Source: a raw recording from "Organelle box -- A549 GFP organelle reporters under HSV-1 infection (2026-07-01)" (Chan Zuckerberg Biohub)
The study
Live A549 human lung adenocarcinoma cells, each well carrying one GFP-tagged organelle marker, are left uninfected or given mCherry-tagged herpes simplex virus 1 (HSV-1) at MOI 3 and imaged on a spinning-disk confocal.

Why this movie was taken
It is one of 16 fields from infected well B4 with the ACTB marker; 9 uninfected fields come from well A4. The collection pairs organelle, label-free, virus and DNA images. Nobody chose this field for what it shows, and fields of one well may overlap and are not independent replicates. Top left: GFP-tagged ACTB (actin cytoskeleton), a maximum projection that may not span the whole cell depth. Top right: label-free phase, one plane. Bottom left: viral mCherry, which fills infected cells, one plane. Bottom right: Hoechst (DNA), one plane. There are 7 frames, at 0, 3, 6, 9, 12, 15 and 18 h after virus was added; 0.351 µm per pixel. Cells can move, divide or detach unseen between frames. Fluorescence is reduced in size and shown at fixed contrast with gamma 0.7; the brightest parts can saturate. Bleaching, drift and focus are not corrected.

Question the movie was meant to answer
What, if anything, changes in the actin marker, cell shape, nuclei and viral signal over 18 h after virus is added?

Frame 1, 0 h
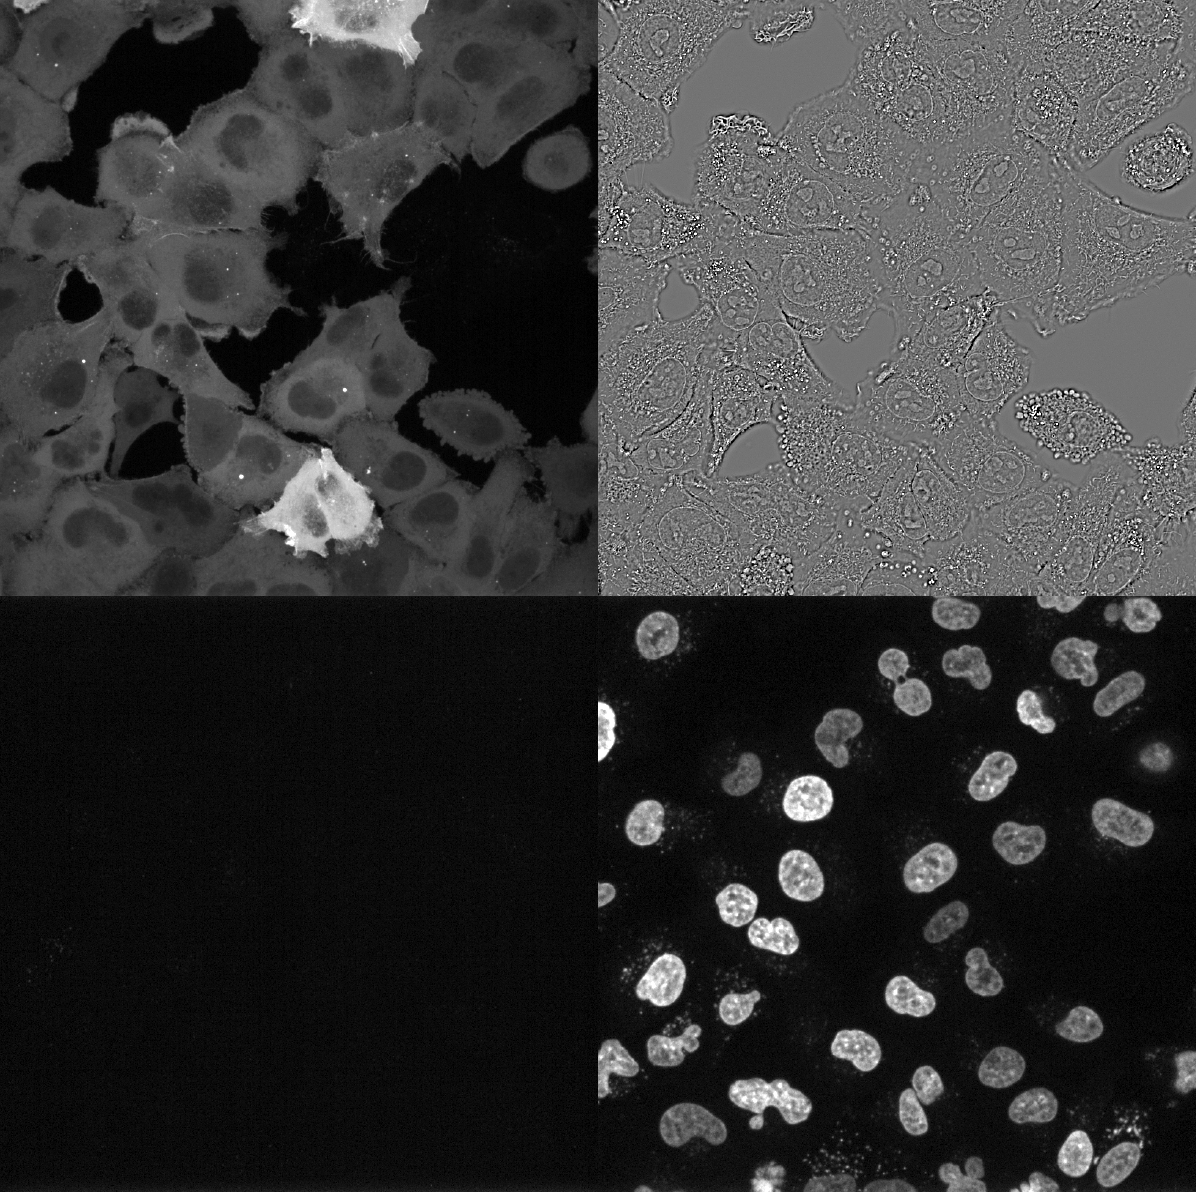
This is a patchy epithelial sheet of A549 lung carcinoma cells whose shape depends on actin: a cortical meshwork under the membrane, protrusive networks at free edges, and a soluble monomer pool that feeds both. HSV-1 challenges that system from the nucleus. In other work, capsids travel along microtubules to nuclear pores and release DNA, and viral genes are then expressed in waves. Replication compartments enlarge in the nucleus and displace host chromatin, while infected cells often lose adhesion and round up. Here, mCherry should report viral gene expression rather than entry itself.

At 0 h the cells look uninfected. The mCherry channel is essentially at background, as expected before the virus has made protein. Most cells are spread and in contact, with ruffled or spiky margins facing the gaps. The cortex is not uniformly quiet, though: one cell facing the right-hand gap and another beside a small gap already carry rows of round blebs, and one cell near the upper right margin is already round. ACTB-GFP is largely diffuse in the cytoplasm and weaker over nuclei, probably because much of it is monomer or fine mesh, with brighter signal at some edges and in small puncta. Expression is uneven: two areas are very bright, while several spread cells right of centre, clear in phase and Hoechst, have almost no GFP, so dark areas there are not empty. Nuclei are oval to lobed, with textured chromatin and visible nucleoli, and show no obvious virus-driven reorganisation.

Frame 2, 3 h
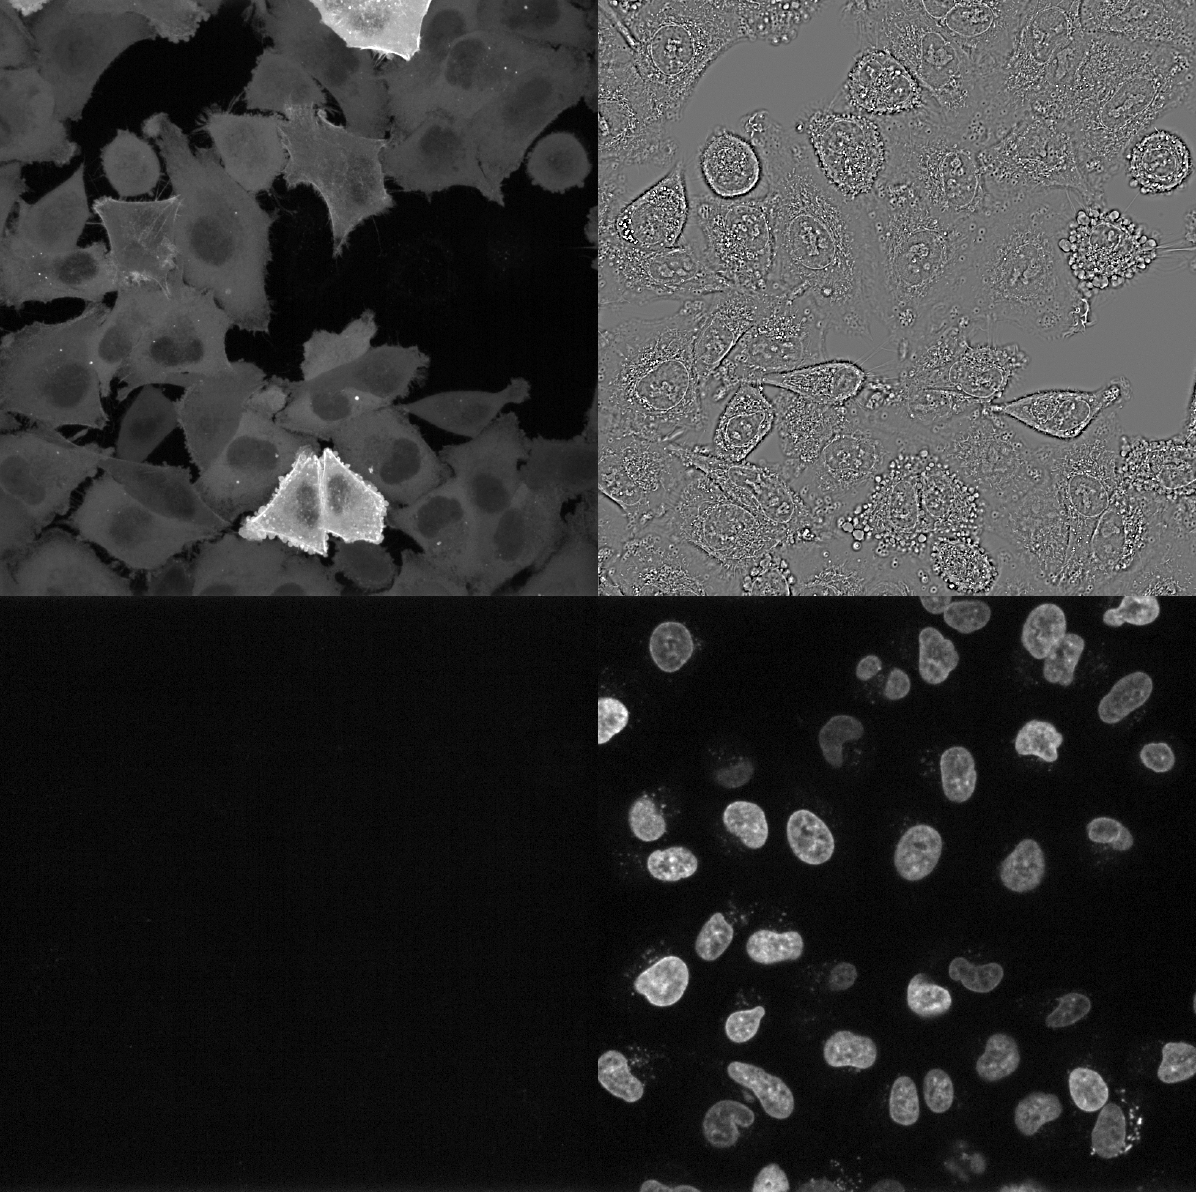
The virus has not yet made detectable mCherry, but several cells are already changing how they hold on to the substrate. The large GFP-poor cell facing the right-hand gap, spread at 0 h, has contracted into a compact body studded with blebs and trailing thin fibres. Its nucleus now looks smaller, which fits a cell pulling inward, though some of it may be out of focus. Other cells have become rounder or spindle-shaped. The strongly GFP-positive pair keeps its ACTB but now shows a clearer boundary between cells and a brighter rim set with round blebs. Blebs form where the membrane lifts from the cortex under pressure, so together with the fine spikes along other margins, probably retraction fibres or filopodia, they suggest that cortical actomyosin tension is outpacing adhesion in places.

The sheet as a whole remains spread, covering about as much of the field as at 0 h, and cells have moved, so ordinary migration contributes. Uninfected fields imaged in the same way gain covered area over this interval, which makes imaging alone an unlikely cause of the contraction; the inoculum or early infection could each drive it. Most nuclei keep textured chromatin without clear replication compartments. Their modest dimming also occurs in uninfected fields, so it is not a viral effect.

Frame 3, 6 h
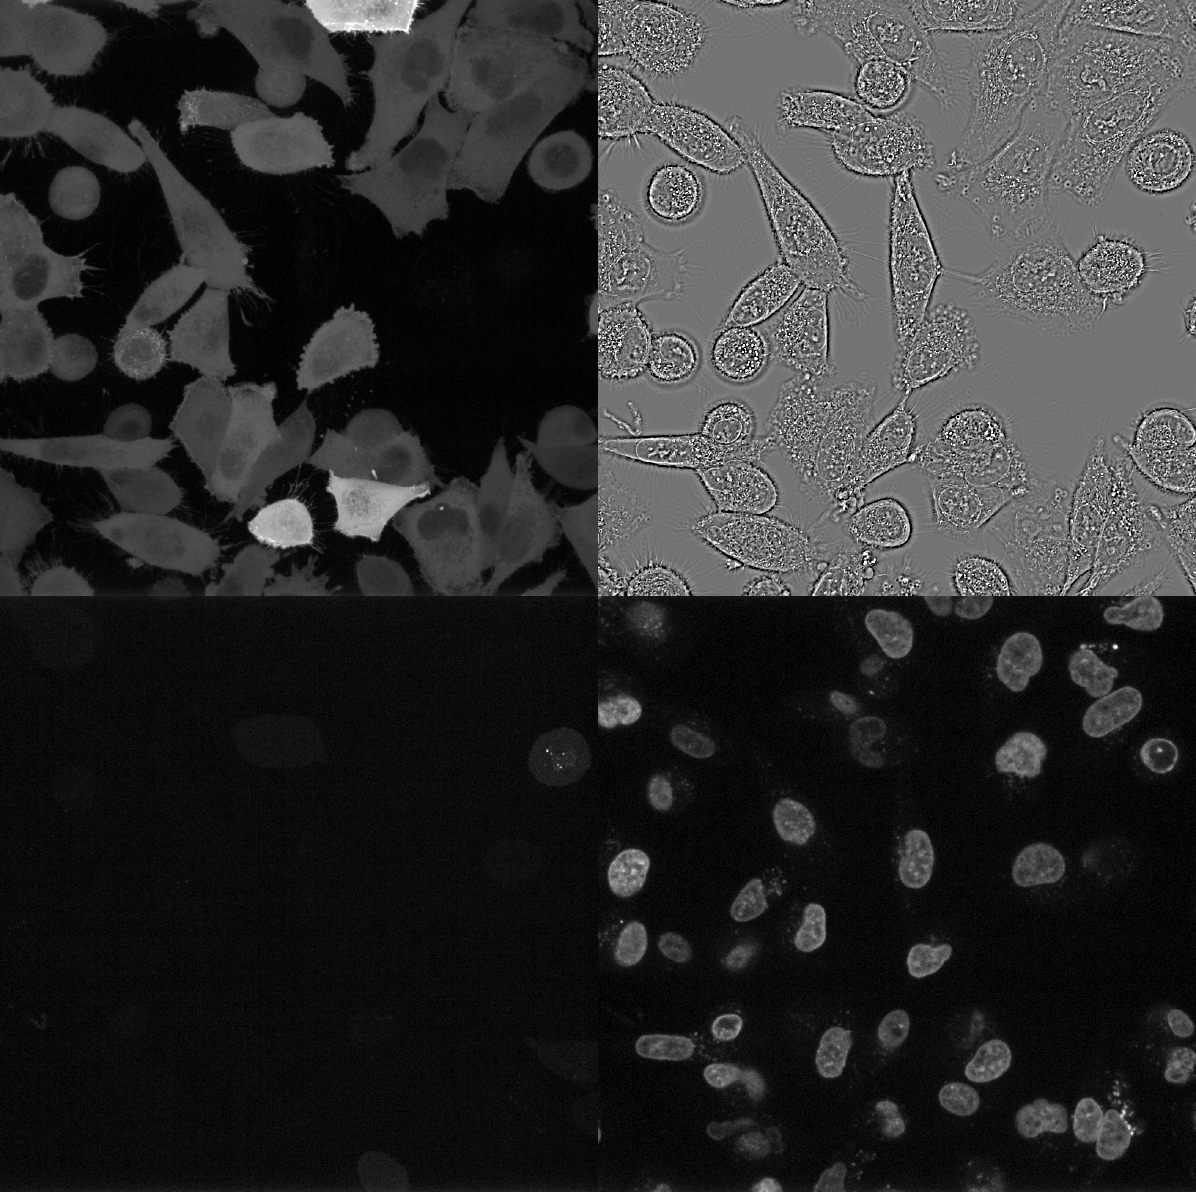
Infection has now reached detectable viral gene expression, and the sheet is breaking into separate cells. The round cell near the upper right margin is furthest along: mCherry fills it faintly, with bright puncta over the nucleus, and its Hoechst signal has become a thin rim around a hollow interior with one central spot. Chromatin pushed outward like this is probably the result of growing viral replication compartments. A round cell at lower left shows a similar rim with barely detectable mCherry. Several other cells, mostly compact, are just above background.

Contraction is much broader than reporter signal. Cells cover roughly 72% of the field, down from about 88% at 3 h. Neighbours have pulled apart into spindles and spheres, leaving retraction fibres, and the ACTB-rich pair has separated, one cell rounding. Adhesions are probably being lost under actomyosin tension. Uninfected sheets go the other way, staying spread and closing their gaps, while other fields of this infected well contract at the same time. The contraction therefore belongs to the inoculated well, not to imaging, although one well cannot separate a viral effect that precedes mCherry from an effect of the inoculum. ACTB persists; its brightness in compact cells may only reflect thickness. Blebs have largely gone from the cell that probably is the earlier blebbing one, so that blebbing was not terminal.

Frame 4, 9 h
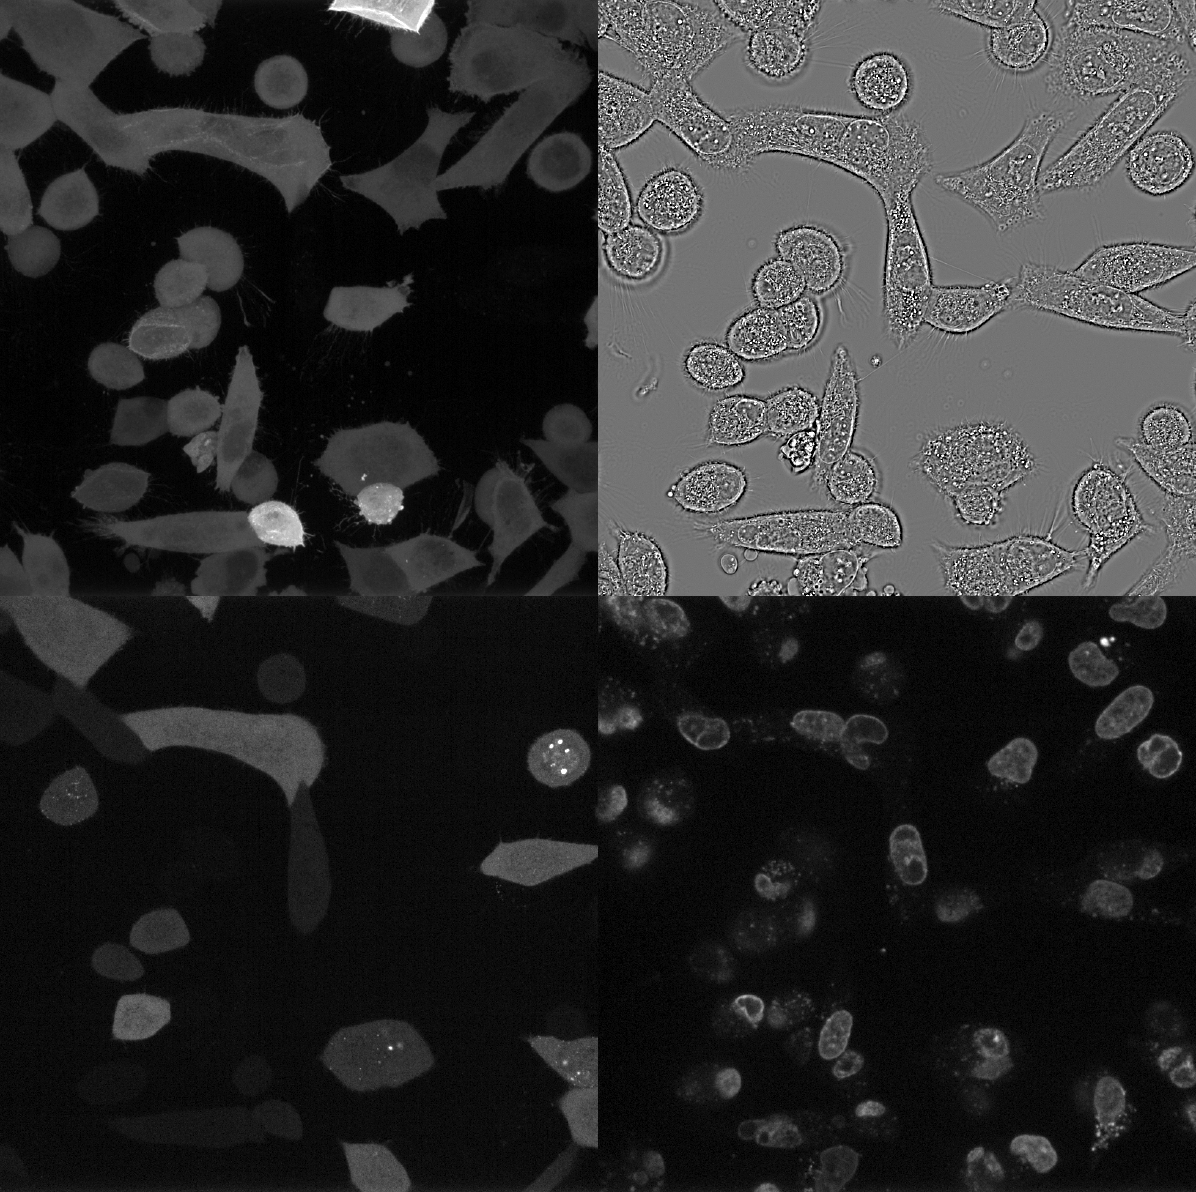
Viral gene expression is now spreading through the population, though cells are out of step. mCherry fills many bodies at very different levels, probably because genome dose and the start of expression vary; in another HSV-1 reporter study, onset differed by more than 3 h between cells even at MOI 5 (PMC5671993). In the round upper-right cell, the puncta over the nucleus have grown brighter and larger, Hoechst forms a rim with internal partitions, and the nuclear profile has grown from about 130 to 180 µm² since 6 h. More nuclei have dark interiors and marginal DNA. Both changes are consistent with expanding replication compartments.

Contraction continues, but does not track the reporter: several elongated or spread cells are strongly mCherry-positive, while some of the clustered round cells are barely above background. One ACTB-rich cell has shrunk from a spread polygon to a ball with puncta and retraction fibres, so its actin is being reorganised rather than lost. A small, fragmented cell nearby looks to be dying, without obvious mCherry.

A long mCherry-filled body in the upper left, crossed by ACTB filaments, contains two nuclei where a pair of overlapping cells lay at 6 h. Only one of that pair was mCherry-positive then; now mCherry is even over both nuclei, with no boundary in phase. Fusion would explain this, but late expression in the second cell, overlap or prior multinucleation could look similar.

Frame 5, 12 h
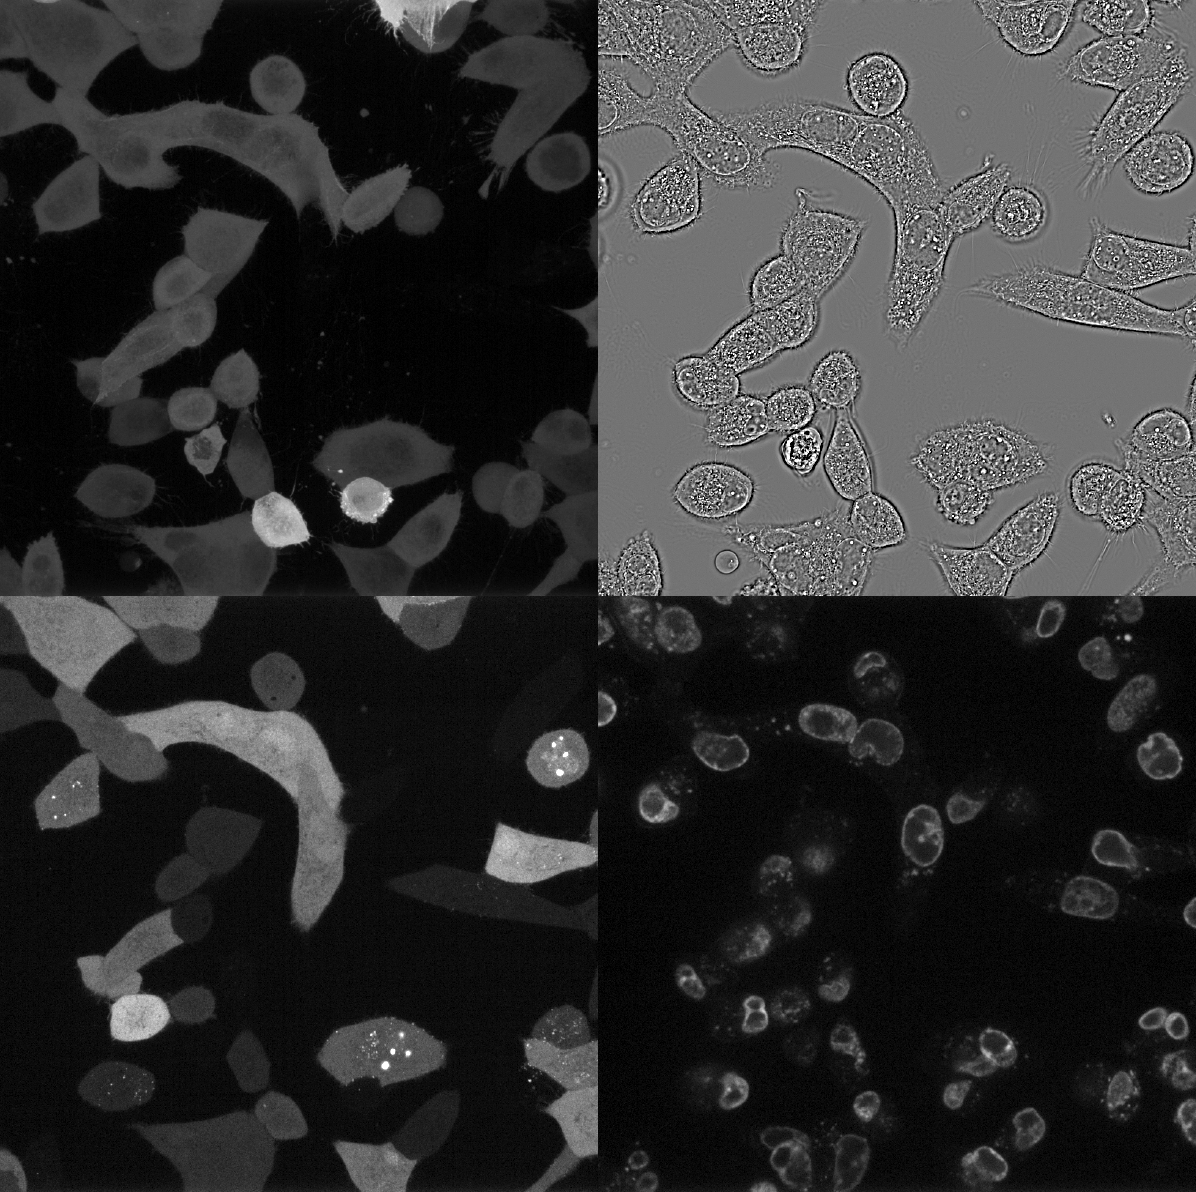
Viral gene expression has intensified and become widespread, with mCherry detectable in most cells but still at unequal levels. In the spread cell at lower centre, a few small puncta have become several large foci over the nucleus, with finer ones around them. These are probably accumulating viral protein, and they form without rounding. More nuclei have swollen-looking outlines with rim-like DNA, consistent with growing replication compartments; the nucleus in the GFP-poor cell below the long body has grown from about 210 to 250 µm² since 9 h.

Contraction is reversible in individual cells. Several round cells in the central-left cluster have become angular or elongated as mCherry rose, so their actin can still drive spreading. Conversely, a stellate cell right of centre has probably rounded with almost no reporter, and the field as a whole has not regained covered area.

The cell below the long body is catching up, from about a quarter to two-thirds of its mCherry, but a step remains at their junction and ACTB-GFP stops there. Cytoplasmic mixing should have levelled both, so fusion there is unlikely. At the lower left margin, by contrast, a weakly positive spindle and a neighbour at background have been replaced by one broad body. It contains at least three nuclear profiles under even mCherry, with no clear internal border. That makes it a candidate syncytium, though overlap of cells with matched signal is not excluded.

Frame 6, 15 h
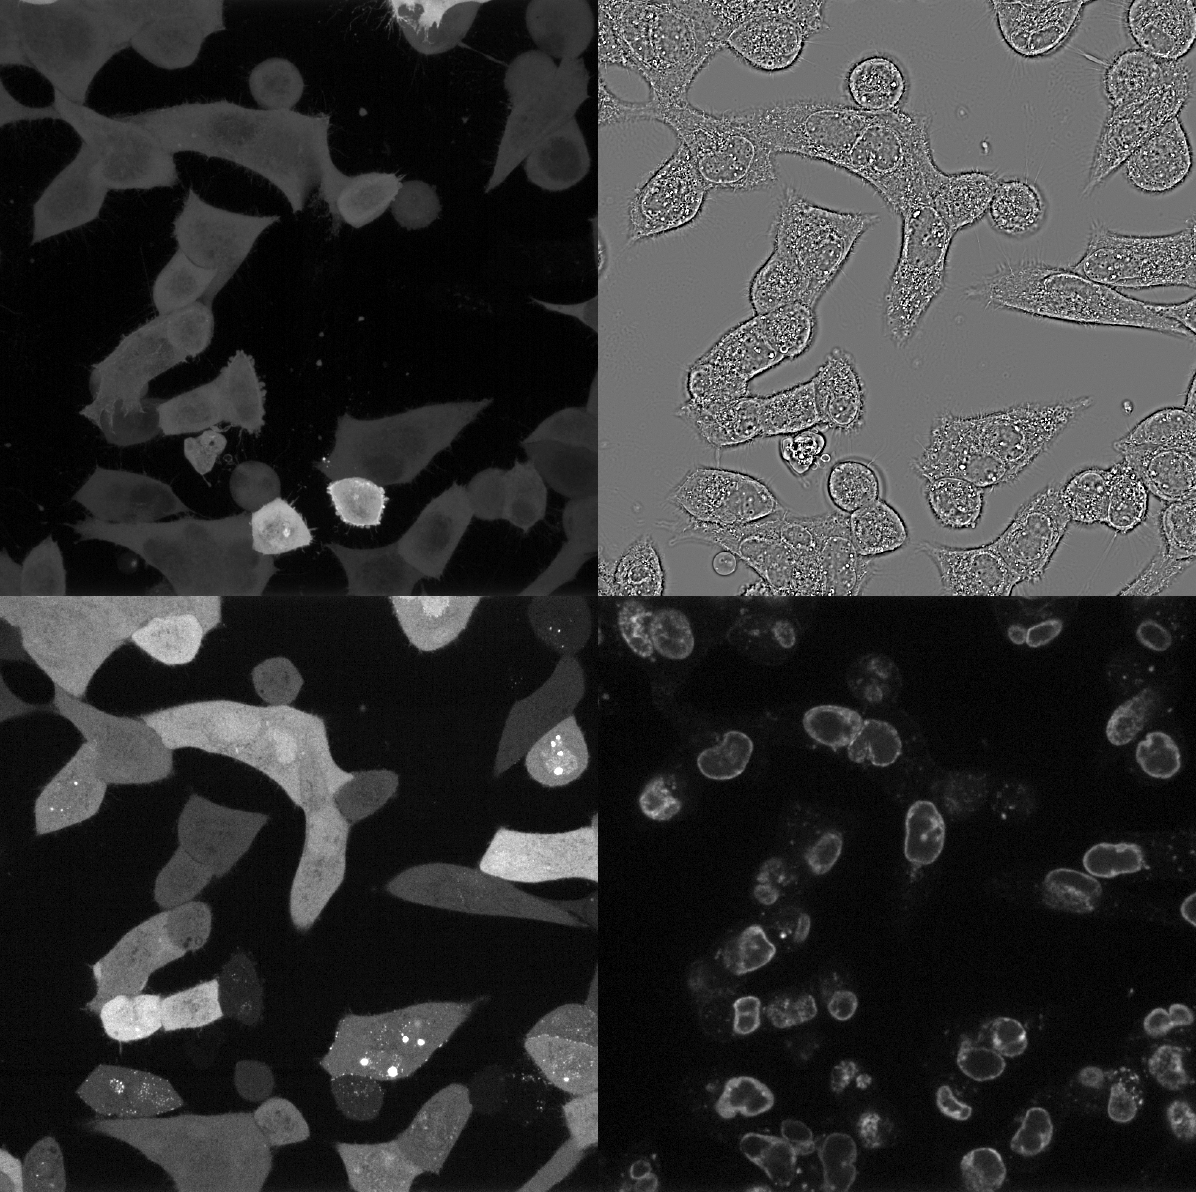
Late-starting cells are now catching up in viral gene expression, and some are spreading as they do so. In the central-left cluster, a dim ball has become a block-shaped cell filled with strong mCherry, and its neighbour has flattened behind a spiky ACTB margin while showing only faint signal and puncta. The compact ACTB-rich cell at lower centre, nearly negative at 12 h, now has dim mCherry and puncta. Infection therefore leaves actin able to rebuild cell edges. A spindle nearby has rounded, however, and the cells together cover no more of the field than at 12 h, so spreading and contraction roughly cancel.

Rim-like DNA with a dark interior is now common, probably from expanding replication compartments, though flattening also brings nuclei into the focal plane. Nuclei in uninfected fields mostly keep filled, textured DNA at this time. In the spread lower-centre cell, the large foci have separated over two adjacent nuclei, and small puncta line its edge; these could be viral protein or particles.

Sharp mCherry steps between most touching cells argue against general fusion, but the multinucleate body at the lower left margin stays evenly filled as its signal doubles. At the upper margin, the very bright ACTB-rich cell has shrunk to a ragged, fibrous patch over an mCherry-filled neighbour. The fragmented cell keeps breaking up without clear reporter, so its death may not be viral.

